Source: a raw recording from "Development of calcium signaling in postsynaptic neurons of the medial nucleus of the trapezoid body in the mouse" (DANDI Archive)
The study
The authors image calcium in neurons of the medial nucleus of the trapezoid body (MNTB), an auditory brainstem relay in which each neuron is driven by a giant glutamatergic synapse, the calyx of Held. Slices come from mice aged one day to three weeks, spanning hearing onset (about day 12), and receive receptor agonists or trains of electrical stimuli.

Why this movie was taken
It is one of many recordings made to compare calcium signalling across ages and stimuli; it was not chosen for what it shows. Male mouse, postnatal day 14, 100 Hz electrical stimulation; stimulus times are not stored. Widefield GCaMP fluorescence (brighter when calcium rises), so out-of-focus light is included. Left: fluorescence at fixed contrast, no bleaching correction. Right: dF/F against each pixel's running 40 s median after linear detrending (black -2.3%, dark grey no change, white +6.8%); slow or sustained changes are suppressed. Paired light and dark edges there suggest movement; horizontal bands or uniform shifts may be optical. No motion correction. 97 frames, about 2 s apart, over 192.3 s: every second raw frame from 31-223 of 240. Scale not recorded; view may be rotated or mirrored. No label identifies individual structures.

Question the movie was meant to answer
Does calcium change in MNTB cells during a recording with 100 Hz stimulation, and if so where, when and for how long?

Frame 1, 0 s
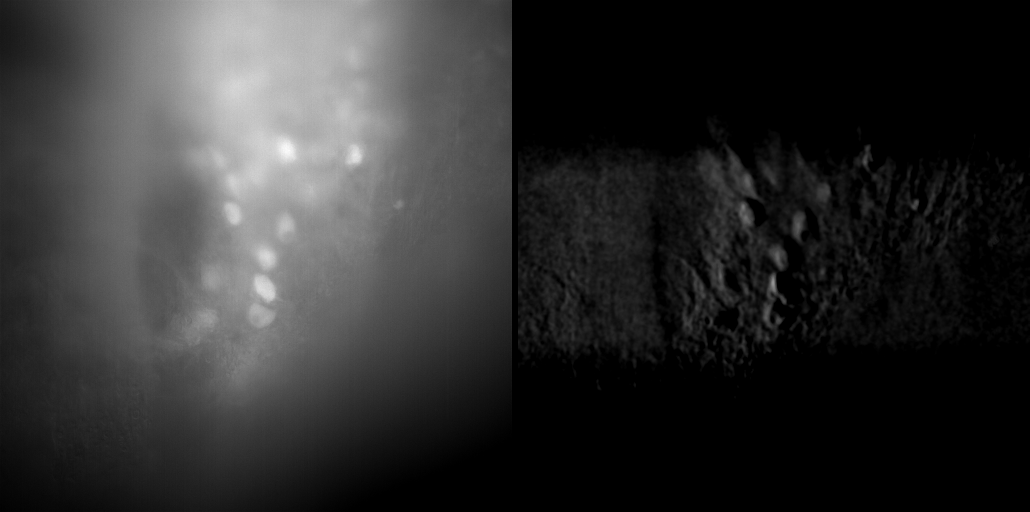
The filmed tissue is a living brainstem slice in which a small group of GCaMP-expressing cells, probably MNTB principal neurons, sits in a hazy strip of labelled tissue. In the intact circuit each principal neuron receives one calyx of Held, whose many release sites deliver enough glutamate, mainly onto AMPA receptors, to fire the cell almost one-for-one with its input. The neuron then inhibits its own targets with precise timing. Each spike opens voltage-gated calcium channels, and NMDA receptors can add calcium; buffers, pumps and exchangers remove it. A 100 Hz train should therefore build up a somatic calcium signal that GCaMP sums rather than resolving spike by spike. At day 14, just after hearing onset, the question is how large and lasting that rise is in a synapse nearing maturity.

At present no cell shows a convincing calcium transient. About eight compact oval somata stand out, but their differing brightness could reflect GCaMP expression, depth or resting calcium. In dF/F, the same somata carry a light edge on one side and a dark one on the other, the mark of slight tissue displacement, and the dark bands above and below span cells and background alike, so they are probably optical.

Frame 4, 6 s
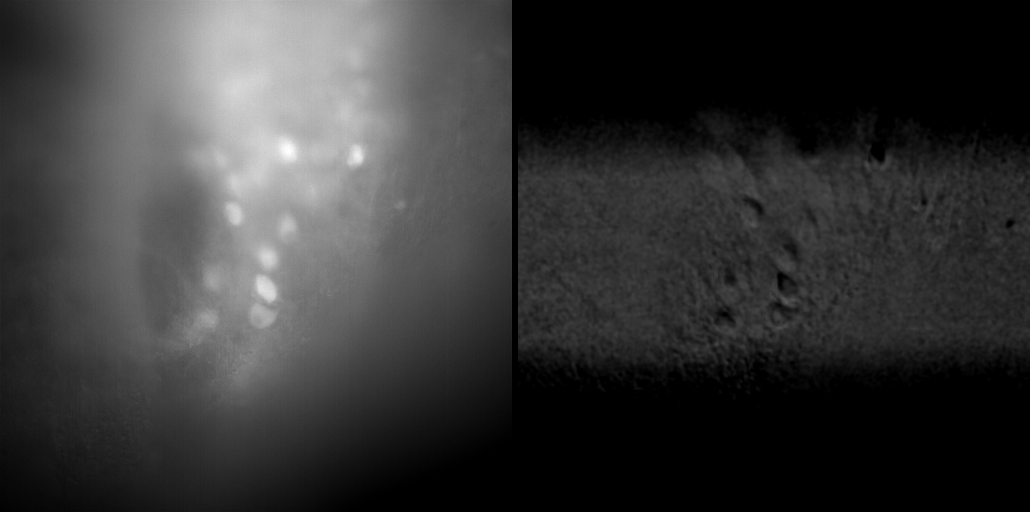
The neurons still show no calcium response. Between 4 and 6 s the tissue itself moved: the somata shifted together by a small fraction of a cell width, keeping their spacing and relative brightness. Their paired light and dark dF/F edges weakened in the same step, so the slice probably settled nearer its median position. This supports the earlier reading of those edges as displacement, and the dark crescents left on several somata need not mean that calcium fell. The accompanying rise in dF/F is even across cells and cell-free background, so it is probably optical rather than a wave of activity.

Quiet somata fit an unstimulated MNTB. A slice cuts the pathway from the cochlea, and in other work low-threshold potassium channels keep principal neurons from firing repetitively without strong calyceal input. Whether stimulation had begun is unknown, and a small or brief transient could be hidden by the movement or fall between frames.

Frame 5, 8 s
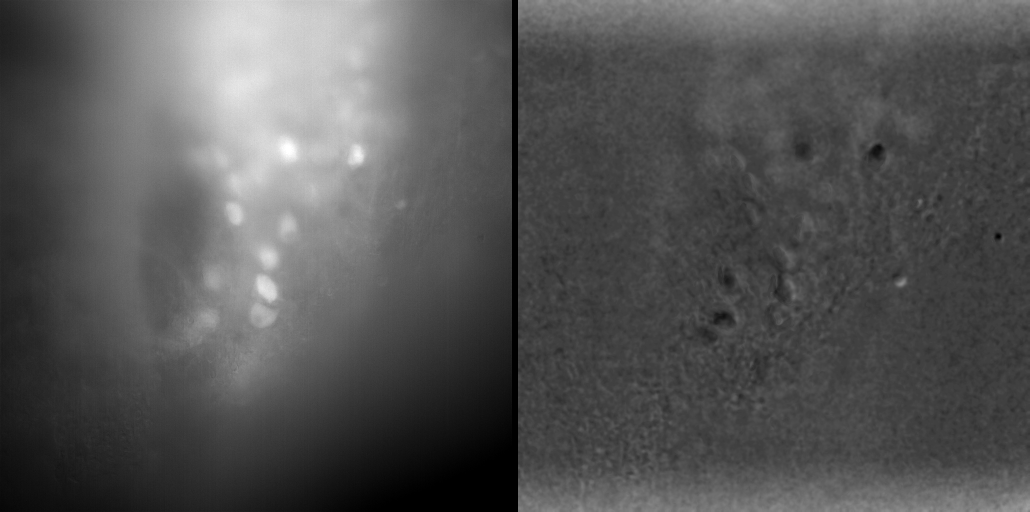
The MNTB neurons still show no calcium rise, so nothing yet points to calyx-driven firing. The light that returned above and below crosses cells and empty background in straight horizontal bands, which fits an illumination or camera-timing effect rather than a wave through the tissue.

With that banding gone from the cell group, four somata can be read more clearly: the two bright ones nearest the hazy tissue and two dimmer ones on the opposite flank lie below their own running median. The darkening now fills much of each soma rather than one edge, so sideways displacement explains it less well than before. Three of them were already dark at 6 s, and their raw brightness barely changes, so this is not a fresh calcium drop. Probably they shifted slightly in focus, or their median is raised by brighter moments still to come. Neighbouring somata keep only faint edges, so any cause differs between cells.

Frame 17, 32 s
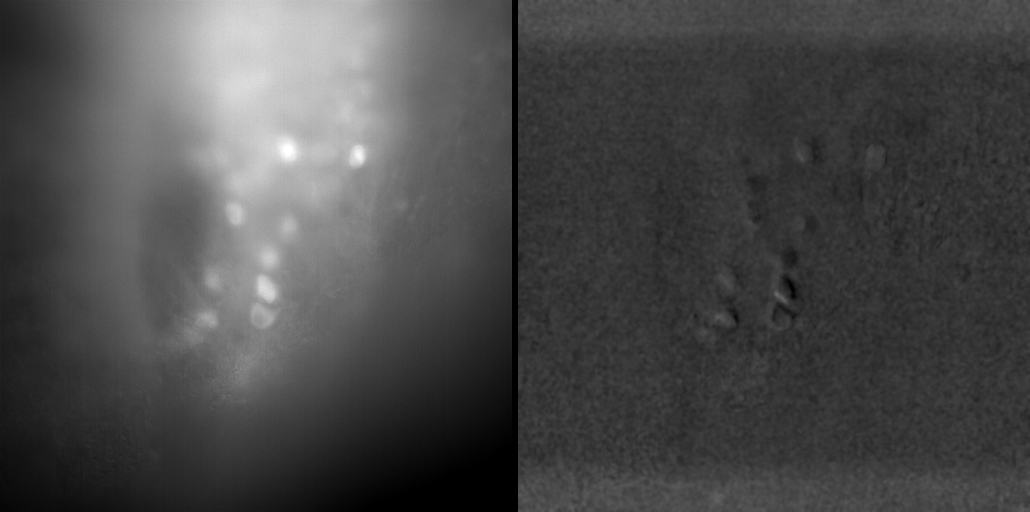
The MNTB neurons still show no calcium transient that looks driven by a 100 Hz train; the slice seems instead to be drifting slowly in position and focus. The four somata that were below their median at 8 s fade toward it by 20-24 s, then turn partly lighter by 32 s, while the central column goes the other way and gains strong dark edges. A shared calyceal volley should raise the responding cells together and fast, whereas this change takes more than 20 s and has opposite signs in neighbours. The flank somata look crisper in raw fluorescence, and the lowest central one now shows a brighter rim around a dimmer centre, probably its nucleus, from which many GCaMPs are largely excluded.

This favours the focus explanation offered at 8 s. The bright soma at the edge of the haze lightens almost evenly, so a small, slow calcium rise there cannot be excluded.

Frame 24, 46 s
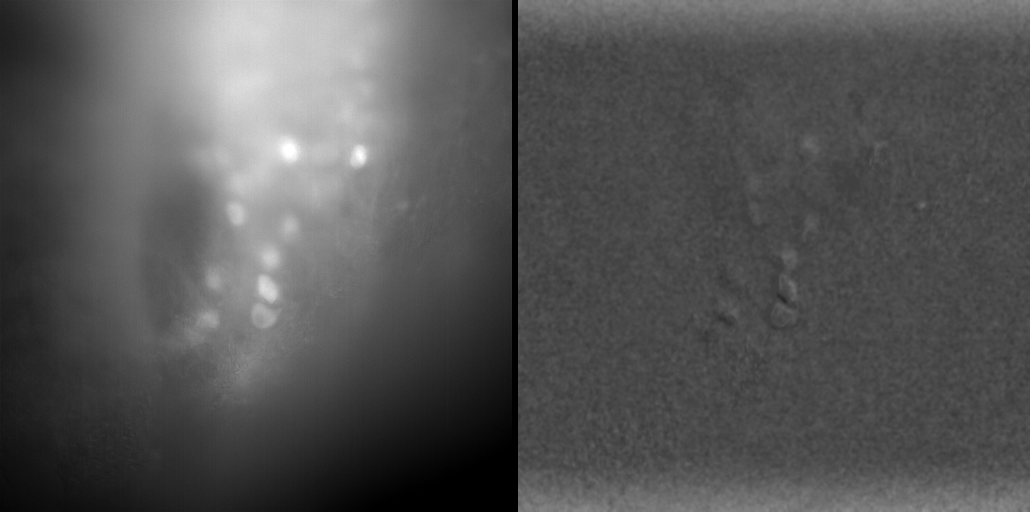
The MNTB neurons still give no sign of a shared calcium response; the slow drift of the slice goes on and has now carried the cells through their median position. The central column loses its dark edges from 36 s, nearly vanishes in dF/F at 42 s, and by 46 s has turned faintly lighter, while the lower flank somata turn partly dark. In raw fluorescence all the somata have moved together by a small fraction of a cell width, with little change in brightness. A running median makes such a steady drift cross zero and reverse sign, with no need for calcium to change.

The soma at the haze edge loses its even lightening mostly between 34 and 36 s, as the column's edges weaken, so the calcium rise left open at 32 s now looks less likely. The upper central somata lighten more evenly than displacement alone predicts, but only weakly and over several seconds. That is probably focus, though a small calcium rise there remains possible.

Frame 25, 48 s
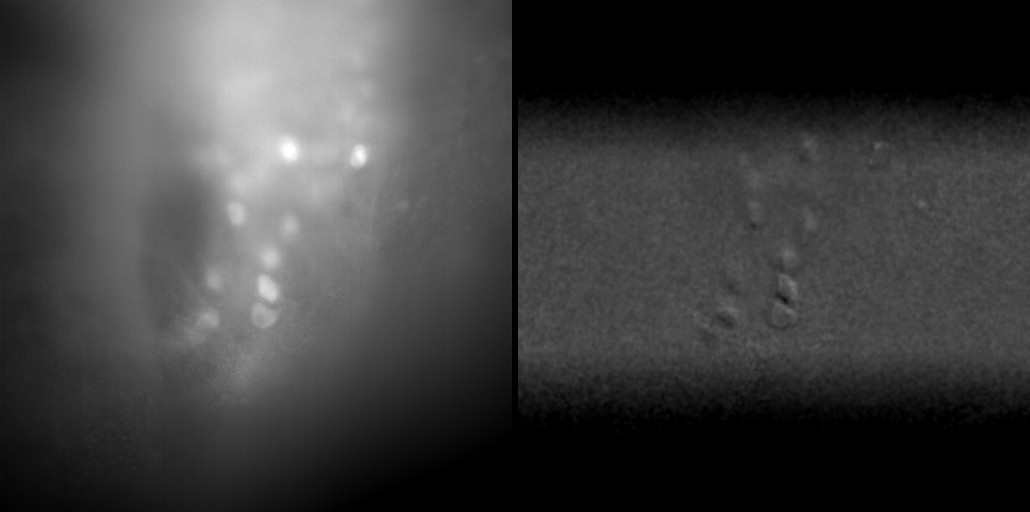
The MNTB neurons still show no calcium rise that a calyceal train would explain; the slice has moved slightly further along its drift. Over these 2 s the paired edges strengthen in several somata at once. The dark cleft between the two lowest central cells deepens, while the lower flank soma and the soma higher on that side each become lighter toward the haze and darker on the opposite side. That shared direction fits small tissue displacement, whereas calcium entering through voltage-gated channels should brighten each soma without a matching dark edge.

The upper central somata stay weakly and fairly evenly light, with no clear step up. Their small rise remains unexplained, with focus still likelier than firing. The dark bands have returned across cells and empty background alike, with raw somatic brightness almost unchanged, so they do not report a calcium fall. They do hide any weak response in the hazy tissue beyond the bright somata.

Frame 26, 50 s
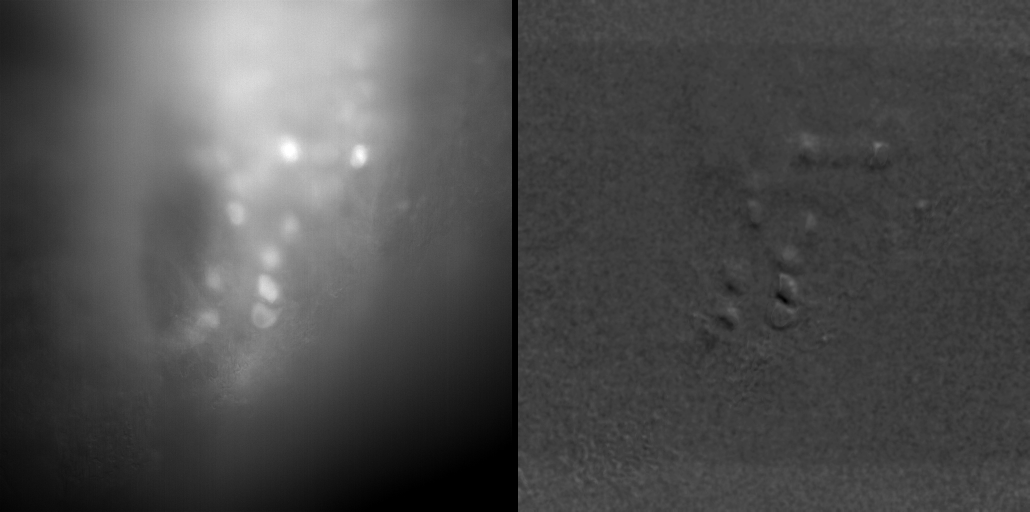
The MNTB neurons still show no calcium response that would fit calyceal drive; the slice has moved a little further toward the haze. The light-toward-haze, dark-opposite pattern now extends to the two bright somata and the faint labelled tissue joining them, and it deepens in the flank somata and in the cleft between the lowest central cells. Fine texture in tissue without clear somata also becomes visible, as expected if the whole slice is shifting rather than individual neurons admitting calcium.

The upper central somata stay weakly light without stepping up, and the one just above the lowest pair now has a darker margin on its far side. Displacement therefore probably explains part of the lightening left open at 46 s, although a small calcium rise is not ruled out.

With the optical banding gone, the hazy tissue is readable again and shows no clear activity at this moment. A brief response at 48 s could still have been missed there.

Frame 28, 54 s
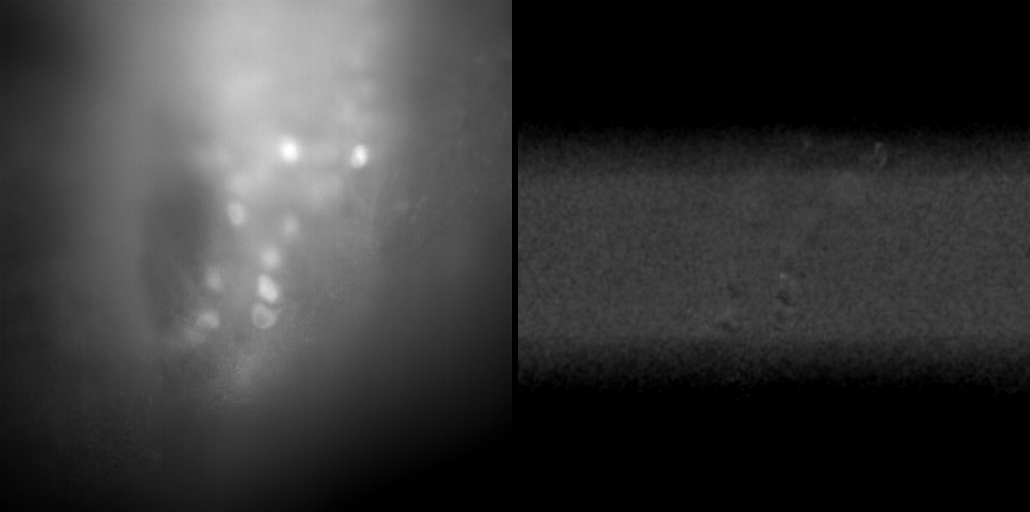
The MNTB somata still show no calcium response to a calyceal train. The slice held its displaced position through 52 s, then by 54 s moved back toward its median, probably with a small change of focus. The paired edges of the flank somata and the dark cleft between the lowest central cells weaken together, and the lowest central cell shows its bright rim and dim centre more clearly in raw fluorescence.

The upper central somata lose their weak lightening in the same 2 s step. Calcium clearance by pumps and exchangers could also end such a signal, but the simultaneous loss of edges in neighbours favours movement or focus, so the small calcium rise left open since 46 s now looks less likely.

Much stronger optical dimming crosses cells and background above and below. It is not a calcium fall, but it would obscure weak activity in the hazy tissue and the two bright somata beside it.

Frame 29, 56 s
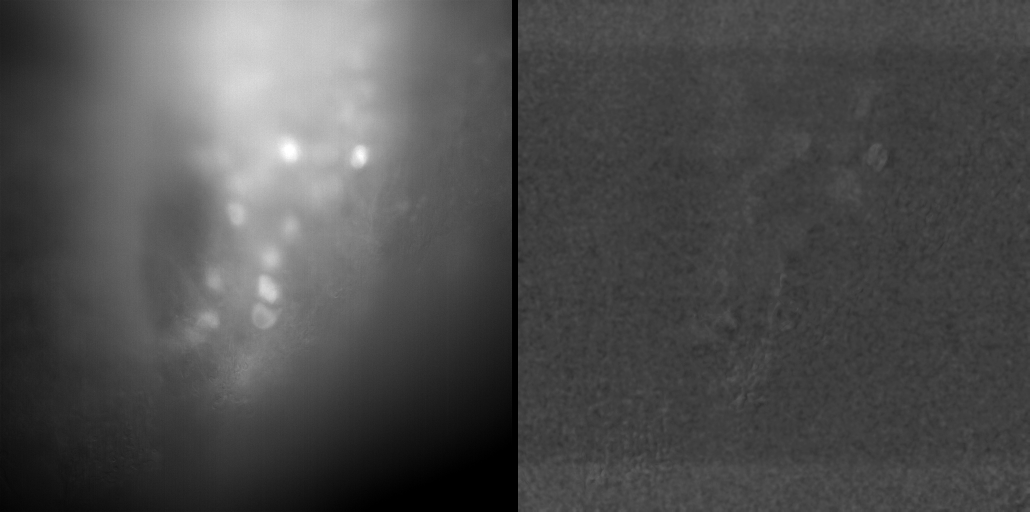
The MNTB neurons still show no shared calcium rise of the kind a calyceal train should produce. With the optical dimming gone, the outer of the two bright somata is weakly and fairly evenly light in dF/F. So are the blurred patch of labelled tissue beside it and another within the haze, perhaps out-of-focus cells. A small calcium rise could do this, but the raw fluorescence barely changes, and part of that soma was already light at 54 s through the dimming, so its onset cannot be timed.

The central and flank somata do not join in. They keep only faint edges, while thin texture reappears in tissue without clear somata, which points to renewed slight movement or refocusing of the slice. The lowest central cell's bright rim also stands out less from its centre in raw fluorescence, as a focus change would produce. Focus is therefore the likelier cause of the lightening too, though calcium entry in that one soma is not excluded.

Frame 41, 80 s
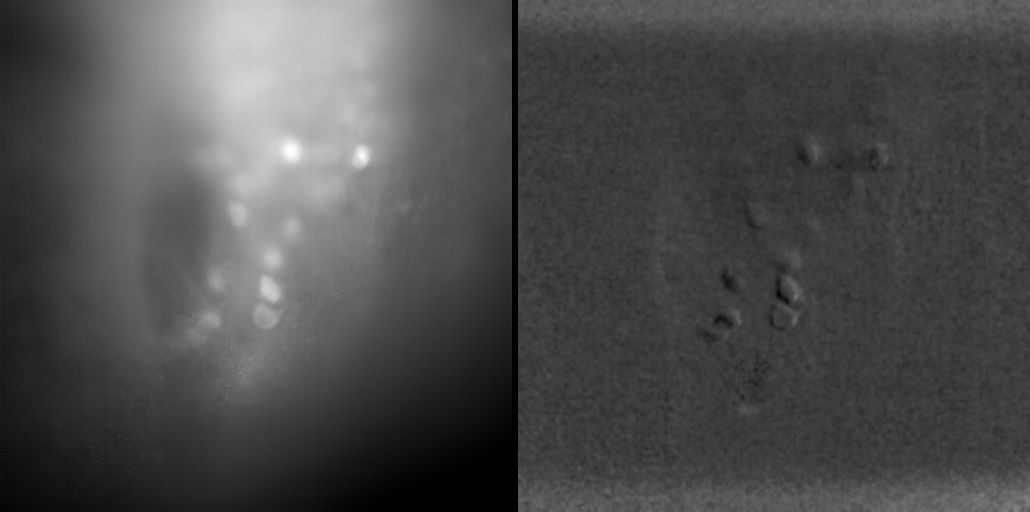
The MNTB neurons still show no shared calcium rise that calyceal drive would explain; movement of the slice dominates again. The upper central somata darken by 60 s and recover by about 72 s. Between 72 and 76 s paired edges then strengthen across the whole group and persist to 80 s, most somata being darker toward the flank cells and lighter on the opposite side. The raw somata shift the same way together, with little brightness change.

The two lowest central cells are lighter overall, the lowest mainly around its rim. Calcium rising in cytoplasm around an indicator-poor nucleus could produce that ring, but so could sharper focus, and the flank somata darken in the same step, so movement plus refocusing is likelier.

The outer bright soma loses its even lightening by 64 s and then shows shifting edges, which weakens the case for calcium entry there. The blurred patch beside it stays lighter until about 68 s, then fades. Slow activity in an out-of-focus cell is possible, but focus drift would look similar.

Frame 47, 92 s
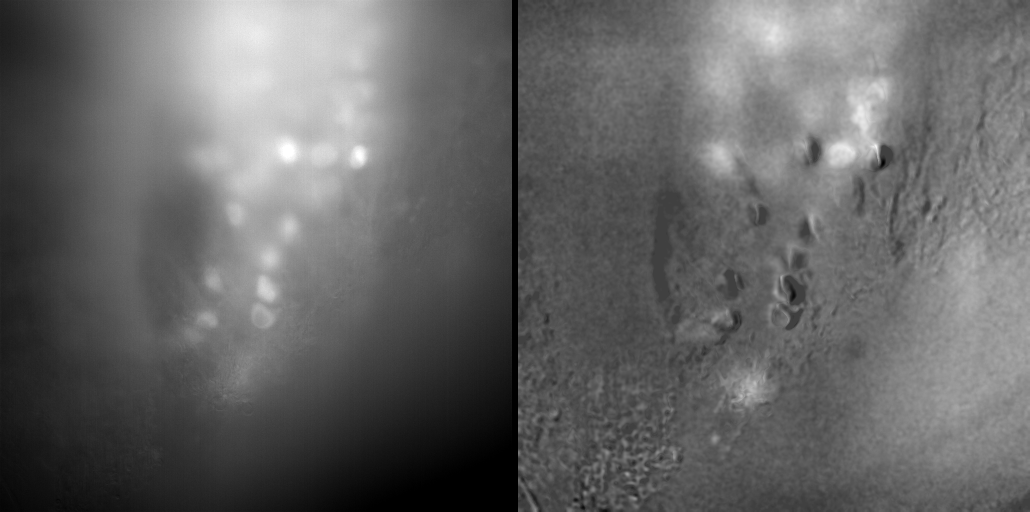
Several cells in and beside the haze now probably raise their calcium, the first convincing candidate for a stimulated response. Between 90 and 92 s a compact soma between the two bright ones fills evenly with light and roughly doubles its excess over the surrounding haze. The top soma of the central column fills as well, gaining about half again, and blurred patches in the haze and at its opposite margin brighten in the same step. Neurons driven together by activated calyces would do this, with calcium entering during spikes faster than it is cleared. What I earlier called faint labelled tissue joining the bright somata therefore includes a cell.

The slice jumps sideways by about a tenth of a cell width in the same step, so clear somata carry paired edges. Followed with the tissue, most of them gain little, so the response is uneven; perhaps only some calyceal axons survived slicing or were recruited. Refocusing may add to the brightening, including the speckled patch below the column.

The broad glow away from the cells was already there at 90 s, before the cells brightened, so it is probably optical. In another 100 Hz recording from this mouse a jolt and a similar glow come at nearly the same time, so both may belong to the stimulation protocol.

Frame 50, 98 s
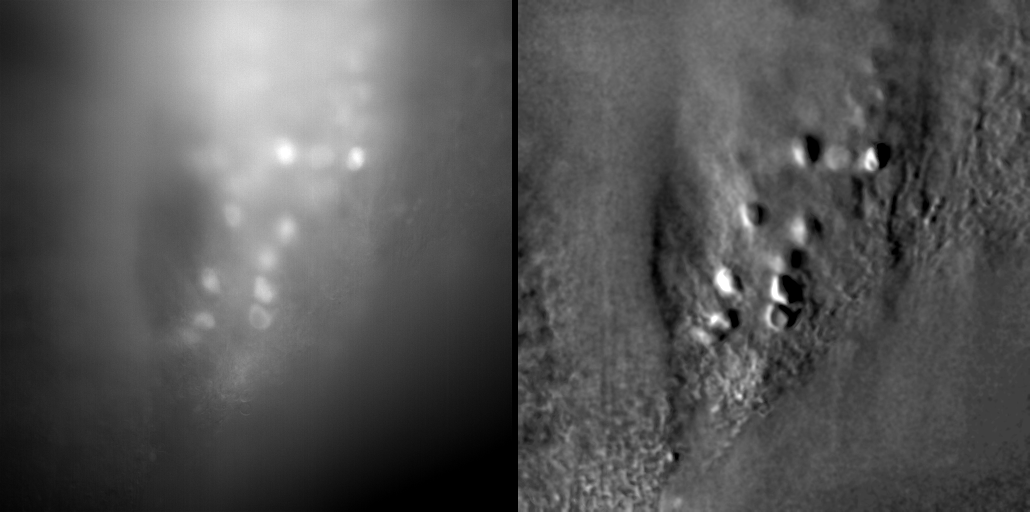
The responding cells now separate into a fast and a slow group. The blurred haze patches brighten further to 94 s, lose roughly half their rise by 96 s and largely blend into their surroundings by 98 s. A rise within 2-4 s and a slower fall fit a short train opening calcium channels, with buffers, pumps and exchangers then clearing calcium while GCaMP unbinds it.

Two clear somata respond too. The upper flank soma fills between 92 and 94 s, to about 80% above its earlier excess over its surroundings, and the top soma of the central column nearly doubles. Neither narrows as a cell coming into focus should, and the other clear somata change by little more than a tenth. These two and the soma between the bright ones keep most of their gain at 98 s, so calcium there probably falls more slowly.

The slice is displaced by about a third of a cell width at 96 s and has begun to return by 98 s. It lay nearly as far over at 0-4 s, when the upper flank soma was dimmer, not brighter, so displacement does not explain that cell. The top column soma was brighter then, so position or focus may supply part of its gain.

The distant glow fades over the same seconds, but because it preceded the cells it is more likely optical than light scattered from them.

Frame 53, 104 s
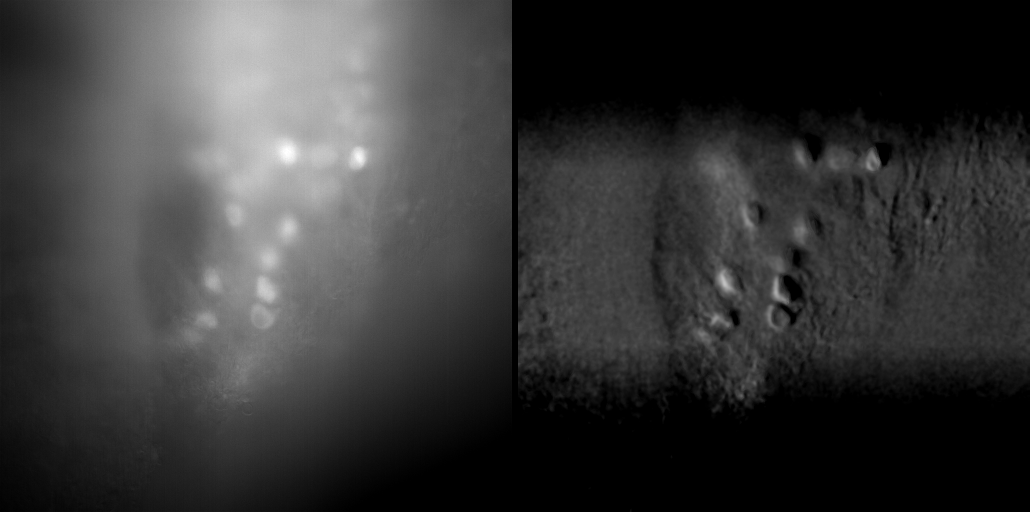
The MNTB cells show no second shared calcium transient; the somata that brightened are recovering slowly while the slice relaxes back from its sideways jump. Paired edges in the flank somata, central column and two bright somata weaken gradually from 98 to 104 s as the raw somata move back together.

The upper flank soma still fills evenly in raw fluorescence and has lost about a third of its gain over these 6 s. The top column soma has lost only about a tenth, and the soma between the two bright ones about a fifth. Calcium falling as buffers, pumps and exchangers restore rest would explain this order-of-ten-seconds decline. The returning slice moves over the same period, so a changing focus may contribute, most easily in the top column soma. The lower flank soma changes little beyond its edges, which fits displacement.

At 104 s a blurred patch at the haze margin, beyond the upper flank soma, seems to stand out more. Its raw brightness has scarcely changed since 98 s, however. It is better read as what remains of its earlier rise, made more obvious by the strong optical dimming that borders it and hides the haze beyond, than as a new response.

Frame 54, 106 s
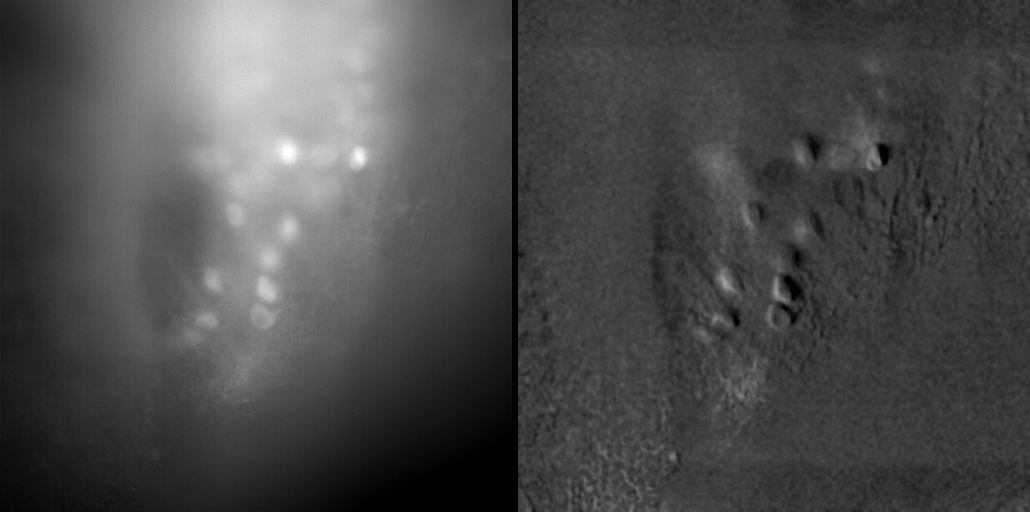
The MNTB cells still show no second shared transient. With the optical dimming gone, the haze that responded around 92-94 s lies mostly near its running median, so a strong, widespread response there at this moment is unlikely, though a brief one under the dimming at 104 s could have been missed.

The out-of-focus patch beyond the upper flank soma stays light without growing, so the dimming did not create its lightness. A cell there may be holding slightly raised calcium left from the transient, but a focus shift would also persist. A diffuse glow now shows around the outer bright soma, with fainter spots along the haze edge beyond it. These could be deeper cells with slightly raised calcium, but their onset cannot be timed.

The slice keeps returning, a little more slowly, so the paired edges of the clear somata fade only slightly in this step. Under those edges the upper flank and top column somata remain brighter than before the jump, and the soma between the two bright ones remains weakly light. A slow calcium tail fits all three, with altered focus a possible contributor.

